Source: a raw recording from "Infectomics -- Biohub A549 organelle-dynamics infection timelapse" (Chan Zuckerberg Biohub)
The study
Live A549 human lung adenocarcinoma cells carrying fluorescent reporters are filmed on a correlative label-free and light-sheet microscope, to follow organelles and markers over time with or without virus. With this marker there are 45 dengue fields (five wells) and 9 uninfected fields (one well).

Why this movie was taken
It is one field of many in a systematic collection, not chosen for what it shows, and may be uneventful. Well B2, dengue virus at MOI 5. Left: fluorescence, green = G3BP1 (cytosolic; gathers in stress granules), magenta = pAL40, a viral infection reporter. From general knowledge, not the record, flavivirus sensors of this kind are anchored in the endoplasmic reticulum and move into the nucleus once cut by the viral protease. Right: label-free phase of the same field, one plane. 67 frames, 30 min apart, from 5 to 38 h after infection (archive's hours post perturbation); virus was added before filming. 0.227 µm per pixel. Fluorescence is a projection that may not span the full cell depth, at gamma 0.7 and fixed contrast; bright parts can saturate. Bleaching, drift and focus are uncorrected.

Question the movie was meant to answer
Do the distributions and brightness of G3BP1 and the infection reporter, and the cells' shape and number, change over this period, and if so when and in which cells?

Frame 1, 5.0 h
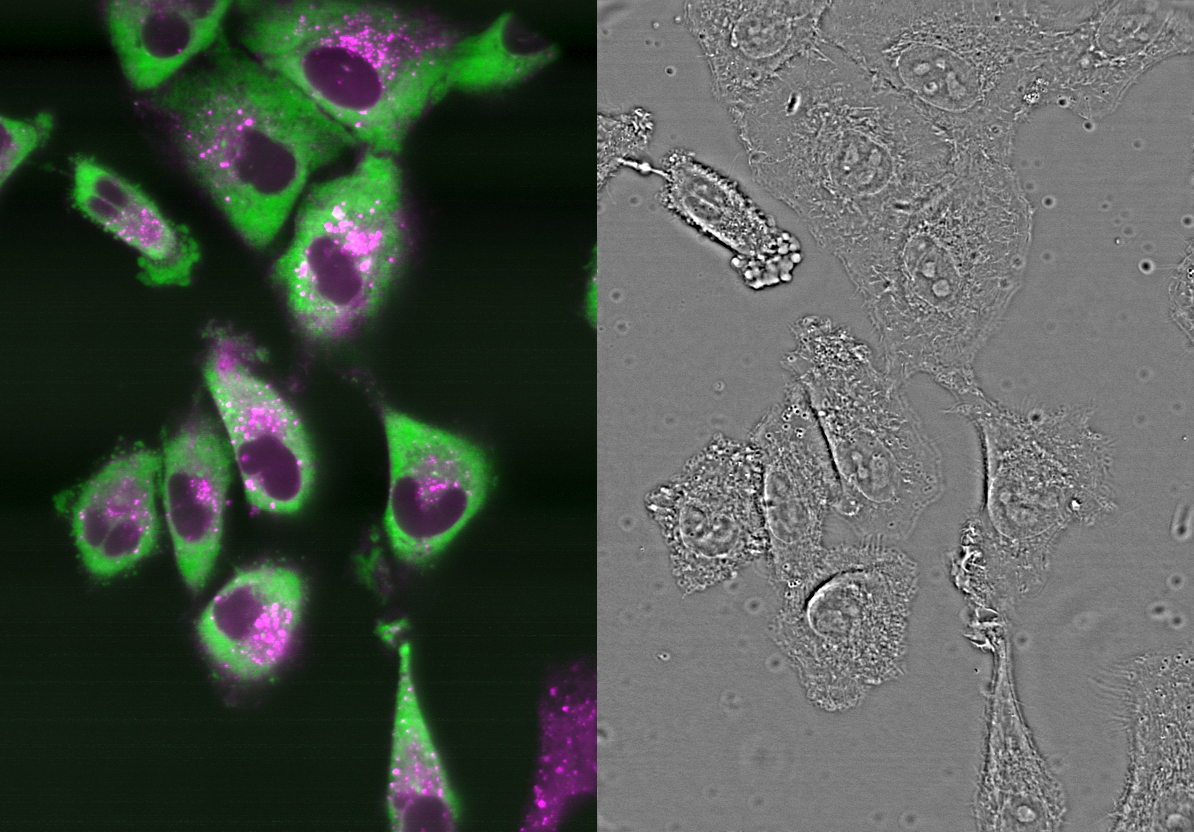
These A549 lung cells carry two reporters that follow opposite sides of an infection. G3BP1 is an RNA-binding protein that stays dissolved in the cytosol while translation runs normally. When initiation stalls and untranslated mRNA builds up, it condenses with that RNA into stress granules. Dengue replicates on ER membranes, and in liver cells it suppresses stress-granule assembly [PMC5225315]. If pAL40 works like related sensors, the viral NS2B-NS3 protease will cut it off the ER and its fluorescent part will enter the nucleus, so nuclear brightening would report viral protein production cell by cell.

At 5 h the cells show no clear response to virus. G3BP1 fills the cytoplasm smoothly and is kept out of the nuclei, with no obvious granules, so no widespread stress-granule response is visible. Most pAL40 is a diffuse cytoplasmic haze, brighter than the nuclei, as expected of uncut reporter on the ER. Bright juxtanuclear puncta hold only about a tenth of the signal and are probably reporter in lysosomes or aggregates; uninfected cells carry them too. One cell at the field's edge carries pAL40 with almost no G3BP1 signal, so expression is uneven. Most cells are spread and attached, with distinct nucleoli, but one narrow cell is already blebbing at one end, too early to blame confidently on dengue.

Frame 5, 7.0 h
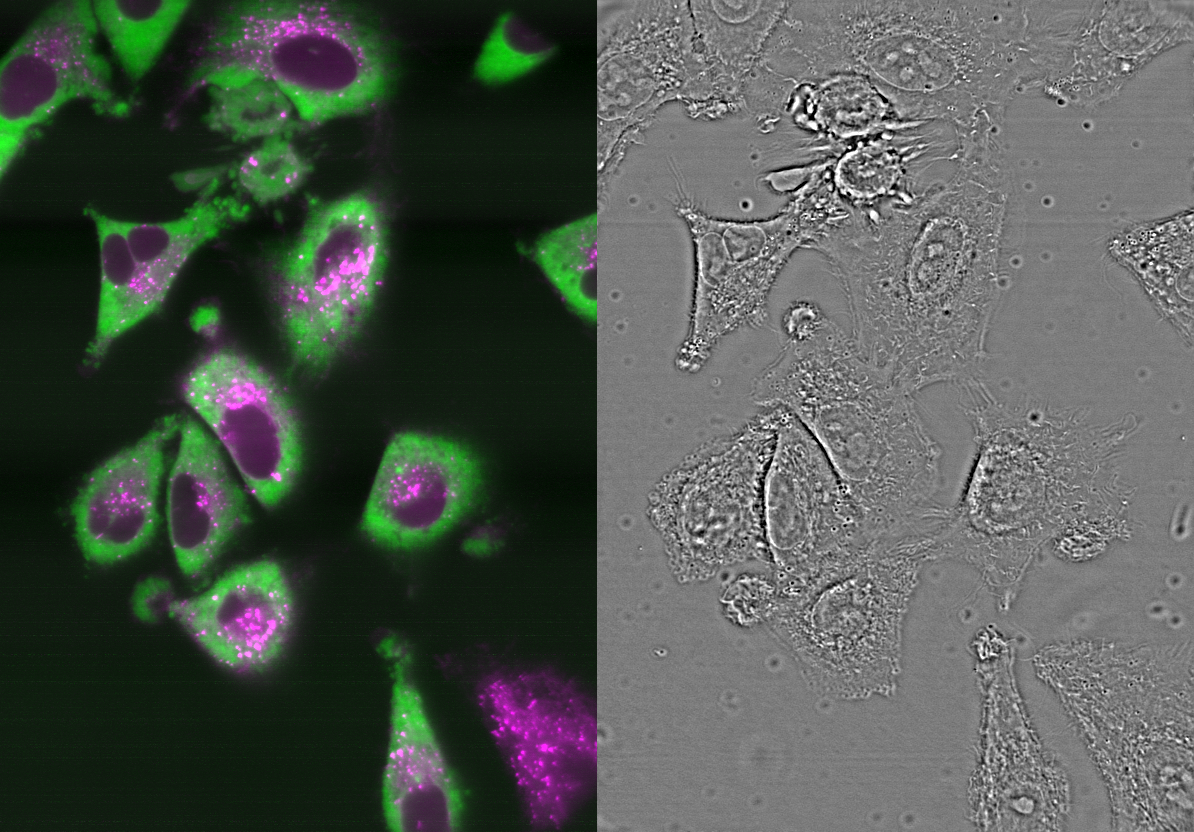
One cell near the top of the group enters mitosis and appears to divide, so early exposure to dengue has not stopped it cycling. At 6.0 h its nucleus still excluded G3BP1; by 6.5 h G3BP1 had filled the nuclear region and the distinct nucleus was gone in phase, as expected when the envelope breaks down. By 7.0 h two small rounded cells sit in its place, still tethered by retraction fibres. Their weaker fluorescence probably reflects rounded cells rising out of the projected depth rather than reporter loss.

The narrow blebbing cell was not dying: it has spread into a triangle with two nuclei, or one deeply lobed nucleus, and pushes a ruffled protrusion toward the new pair. Its blebs were more likely part of motility or spreading.

Elsewhere, pAL40 puncta shift around the nuclei without clear nuclear brightening, and G3BP1 forms no evident stress granules. Neither reporter yet shows a response to infection.

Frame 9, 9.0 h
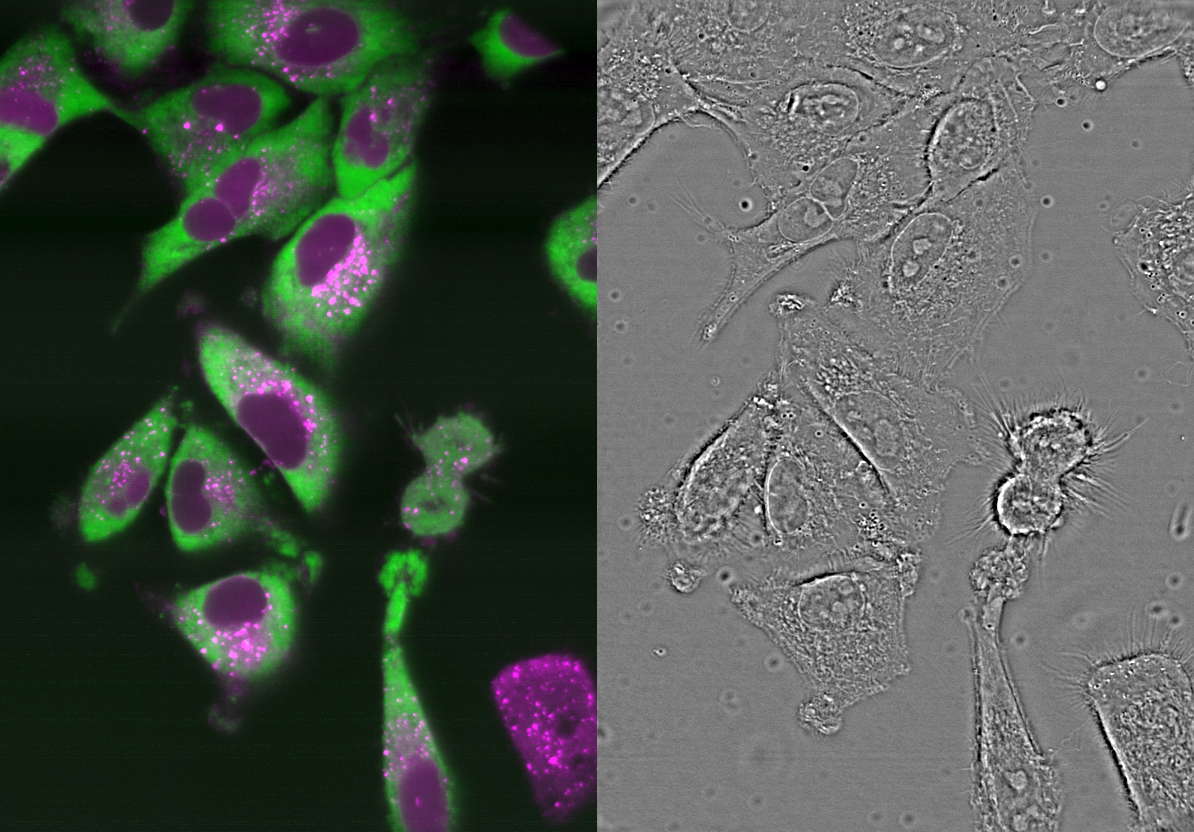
A second cell, the isolated one beside the main cluster, divides, so cycling continues at 9 h despite the virus. At 8.5 h it was still flat, with a lobed nucleus that excluded G3BP1. By 9.0 h it is two rounded lobes joined at a furrow and held by retraction fibres. Envelope breakdown through furrowing therefore took under about 30 min, and both halves inherit pAL40 puncta.

The first pair had already flattened by 7.5 h, with G3BP1 bright again and shut out of re-formed nuclei. This confirms that division and supports rounding, not reporter loss, as the cause of their earlier dimness. The binucleate-looking neighbour has joined them, its two nuclear bodies still side by side.

The pAL40-only cell pulls in its margin by 9.0 h, leaving retraction fibres; its stronger diffuse signal is probably from thickening, perhaps before mitosis, rather than reporter cleavage. Nuclear pAL40 is only beginning to edge up elsewhere: in the long lower and puncta-rich cells it rises by about half between 7-8 and 9.0 h, reaching or passing the level of the cytoplasm, whose haze has thinned. That could be the first cut reporter, though the change is still small. G3BP1 forms no stress granules.

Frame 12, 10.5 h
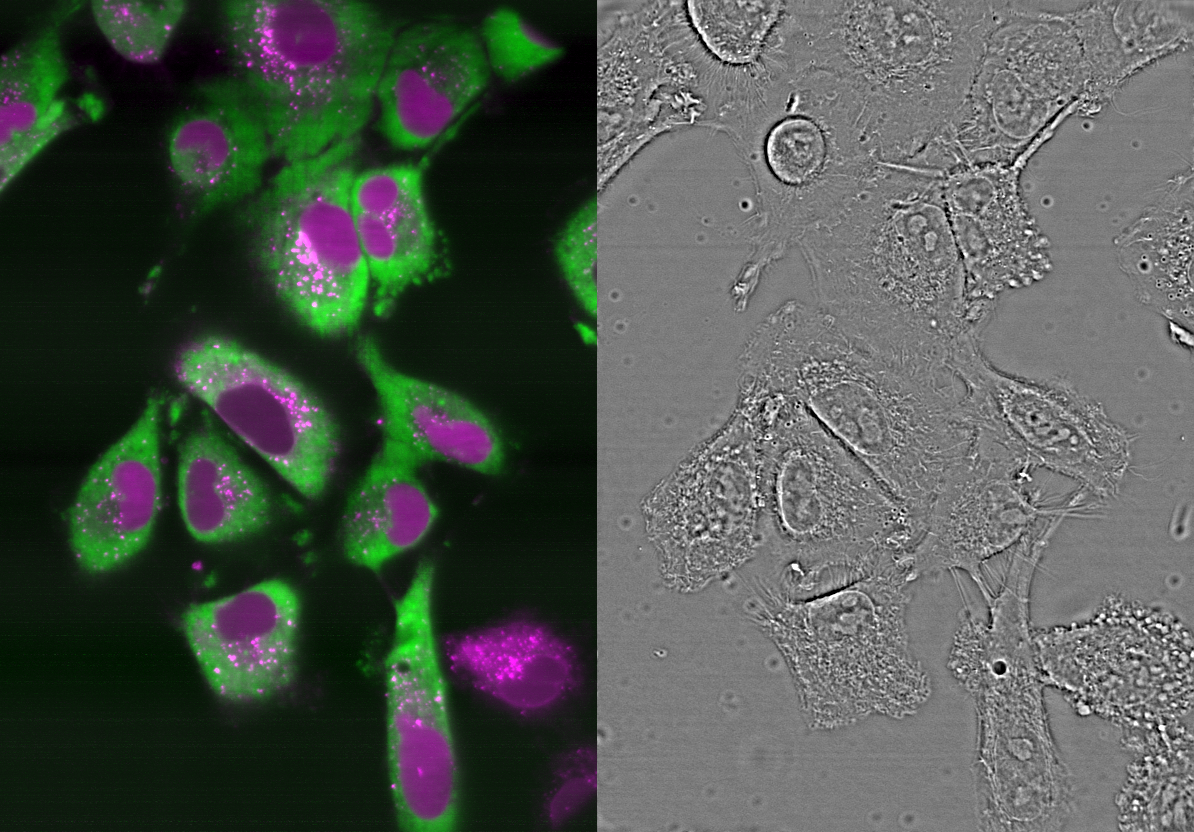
The infection signal becomes clear: nuclear pAL40 has risen in several cells, including the large puncta-rich cell, its migrating binucleate neighbour and the leftmost cell of the central group, whose nucleus doubles in brightness from 8.5 to 10.5 h. Across the field the typical nucleus goes from matching its cytoplasm at 9 h to about twice as bright at 10.5 h. The large central cell's nucleus stays dim, so this is not a field-wide shift in brightness, and two uninfected fields show no such rise. Viral protease is therefore probably releasing reporter for nuclear import, although cleavage itself is not measured.

Division continues. The isolated pair had flattened by 9.5 h, with re-formed nuclei carrying diffuse pAL40. The pAL40-only cell was two rounded daughters by then and respreading by 10.0 h, confirming that its earlier retraction led into mitosis; the fully visible daughter now has a distinct nucleus. A cell at the top edge has rounded, with G3BP1 throughout its former nuclear region, suggesting mitotic entry. Another upper cell has looked rounded since 10.0 h but keeps a nuclear pAL40 body, so its fate is open.

G3BP1 still forms no evident stress granules.

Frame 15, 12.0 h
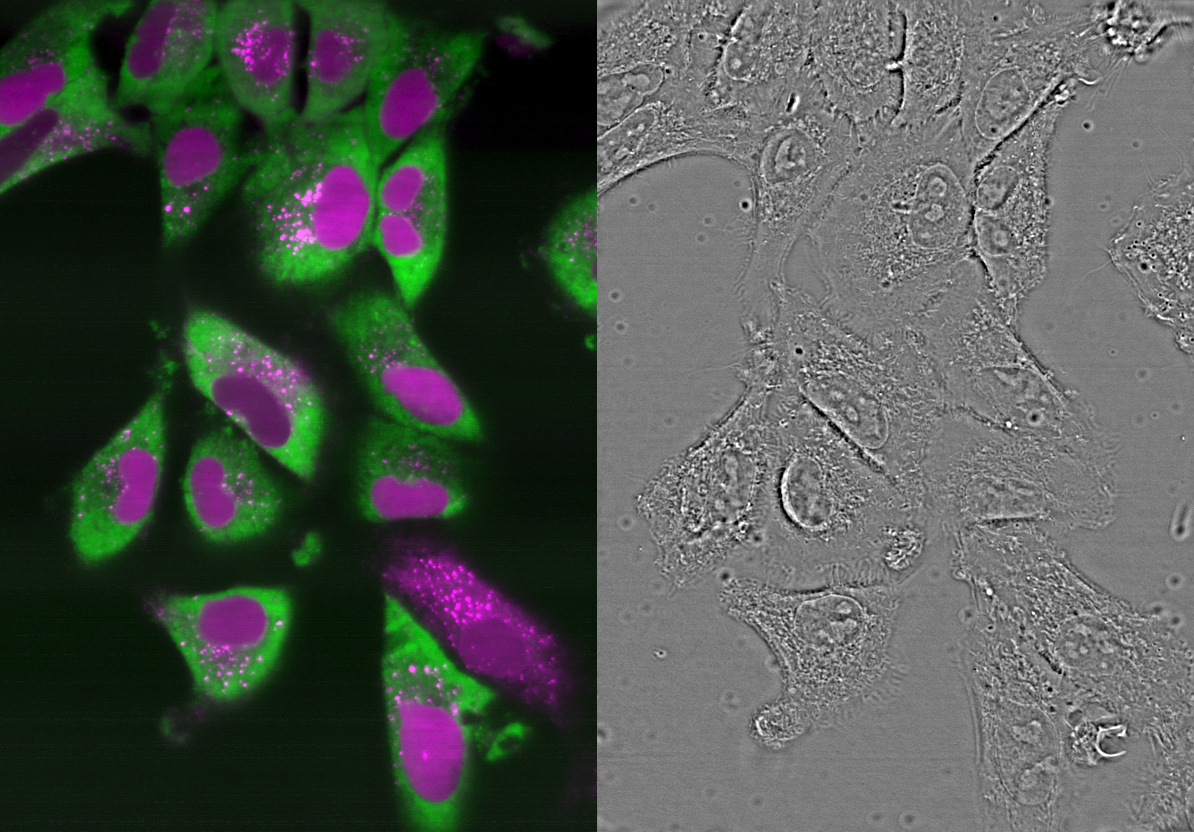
The nuclear pAL40 rise continues and spreads, consistent with viral protease releasing more reporter for import. It is now strong in the puncta-rich cell, its binucleate neighbour, the two cells right of the central group and the long lower cell. The large central cell's nucleus remains much dimmer, and the pAL40-only cell, now elongated and spread, shows little nuclear enrichment, so the response is uneven. Reporter build-up alone explains it poorly: the cytoplasmic haze around the filling nuclei thins, and in two uninfected fields nuclei stay darker than cytoplasm.

The puncta-laden cell at the top divides: still flat at 11.0 h, it is rounded at 11.5 h with G3BP1 throughout and a central chromosome plate in phase, then becomes two daughters with pAL40-bearing nuclei by 12.0 h. Nuclear pAL40 therefore disperses and returns within about 30 min, suggesting a soluble, importable pool; one daughter keeps more puncta. The top-edge cell that had rounded at 10.5 h has a lobed, G3BP1-free nucleus again by 11.0 h, so it has left mitosis, any sister being out of view. The rounded upper cell whose fate was open has respread undivided.

G3BP1 remains smooth, without evident stress granules, so nuclear pAL40 can rise without visible granule assembly.

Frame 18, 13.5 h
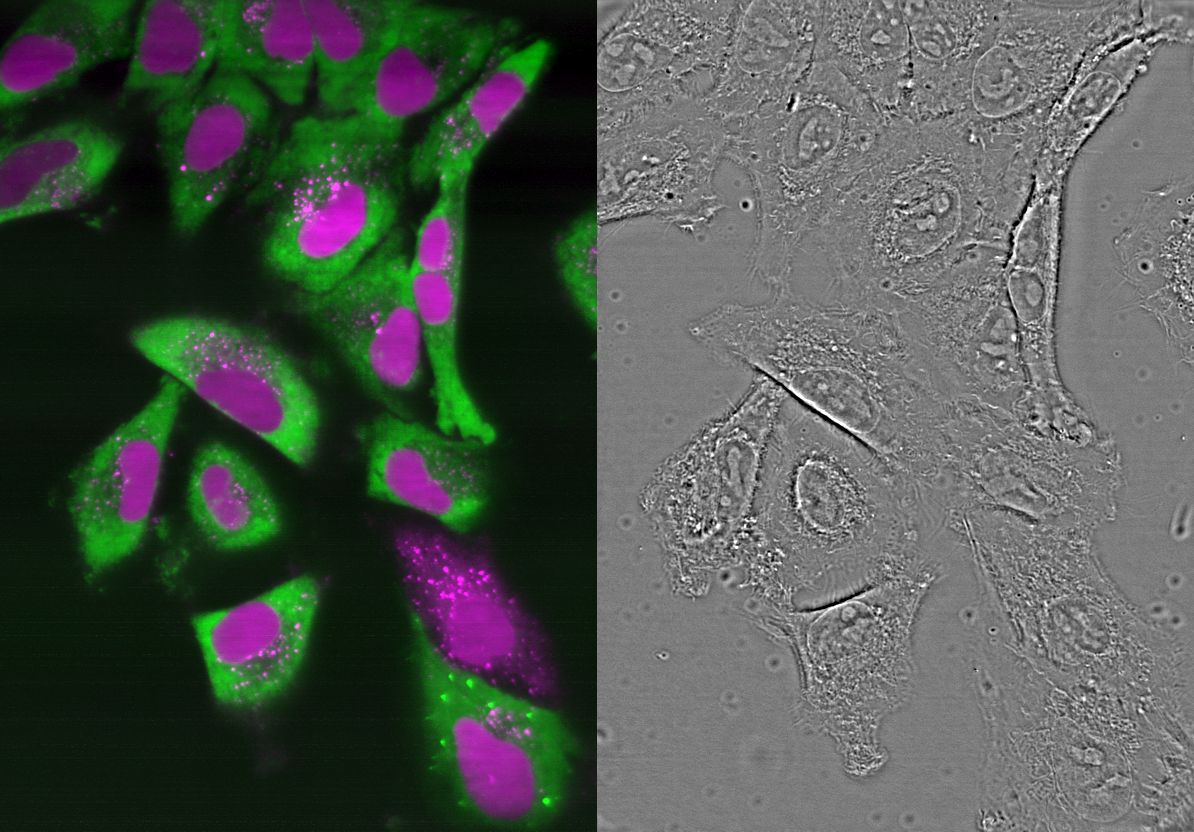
The large central cell, the holdout at 12 h, now joins the pAL40 response. Its nucleus, dark at 12.0 h, brightens at each step to 13.5 h while the diffuse pAL40 haze beside it fades. That reciprocal shift fits reporter leaving the ER for the nucleus better than simple build-up of expression, and so probably reflects viral protease activity; nuclei in two uninfected fields stay darker than their cytoplasm. Nuclear enrichment also grows in the pAL40-only cell.

G3BP1 forms its first stress-granule-like foci. The long lower cell is smooth at 12.5 h but has about seven bright, round bodies by 13.0 h and ten by 13.5 h. Several lie well inside the cytoplasm, up to 5 µm from the cell margin, so membrane folds or adhesion tips would not explain them all, and condensation around stalled mRNA is more likely. The cell's nucleus is already strongly pAL40-positive, so viral stress is a plausible trigger; G3BP1 stays smooth elsewhere.

The cells remain motile: the binucleate cell stretches into a thin spindle and reaches the cell below, while a rounded, blebbing cell at the top edge spreads in behind it. No new division is evident.

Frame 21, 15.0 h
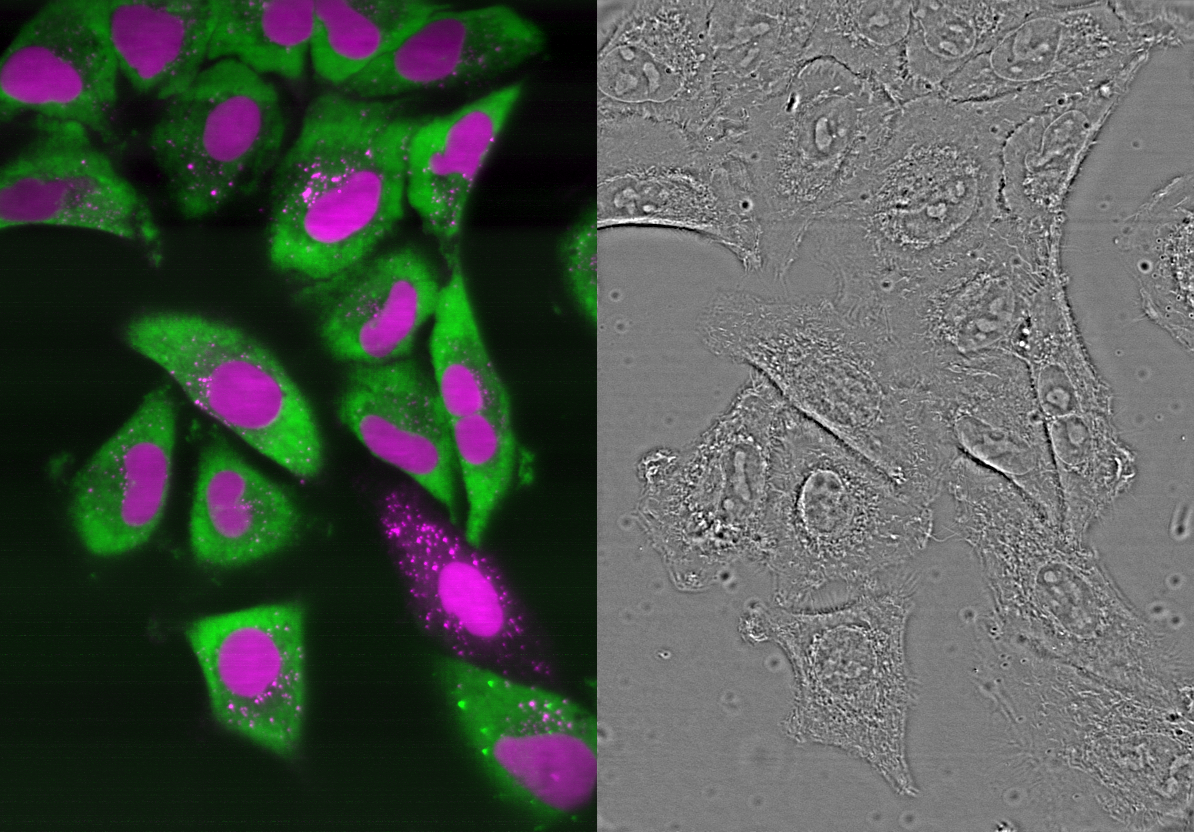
The pAL40-only cell now makes the clearest shift toward the nucleus. From 13.5 to 15.0 h its nucleus brightens step by step into one of the strongest in the field, while the diffuse cytoplasmic haze fades and leaves discrete puncta. The large central cell continues the same exchange. Seeing it in two cells strengthens the case for reporter being released from the ER, probably by viral protease, and imported. The puncta persist over this period, so that pool is not drained as quickly as the haze, as expected of lysosomal or aggregated reporter. The cell at the left edge still has a much dimmer nucleus, so timing or reporter level differs between neighbours.

The long lower cell keeps its stress-granule-like response: some eight to twelve round G3BP1 foci are present at each time from 13.5 to 15.0 h, shifting position as the cell moves partly out of view. Persistence for two hours without obvious growth suggests a steady balance of assembly and loss, with translation perhaps only partly stalled. G3BP1 stays smooth elsewhere.

The binucleate cell shortens and widens from its spindle shape, moving down past its neighbours with a ruffling edge by 15.0 h. No cell visibly divides or dies.

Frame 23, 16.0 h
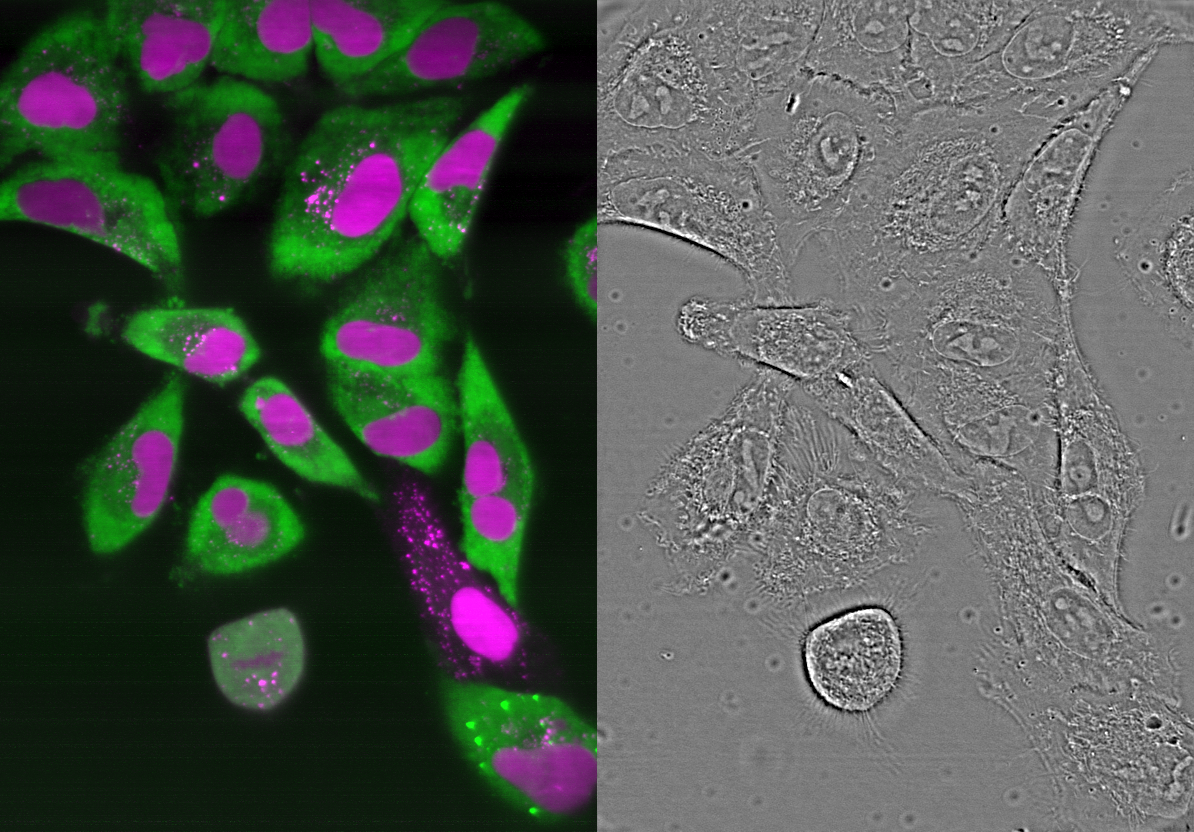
Two cells with strong nuclear pAL40 enter mitosis, so whatever drives the reporter into nuclei has not stopped the cell cycle by 16 h. The large central cell was flat at 15.0 h, then rounded at metaphase by 15.5 h, with G3BP1 and pAL40 mixed around a chromosome plate that G3BP1 avoids. By 16.0 h its two daughters are elongating, with pAL40 already concentrated in their nuclei. Such fast return supports a soluble pool carrying its own import signal. The puncta had clustered mostly on one side of the plate, and the daughter on that side now holds more of them, so they are inherited unevenly. The isolated lower cell reaches metaphase at 16.0 h.

The long lower cell's G3BP1 foci reach their greatest number so far, about fifteen at 16.0 h, and remain confined to this cell. They lie both near the margin and several micrometres inside it, which suits stress granules better than membrane folds or adhesion sites.

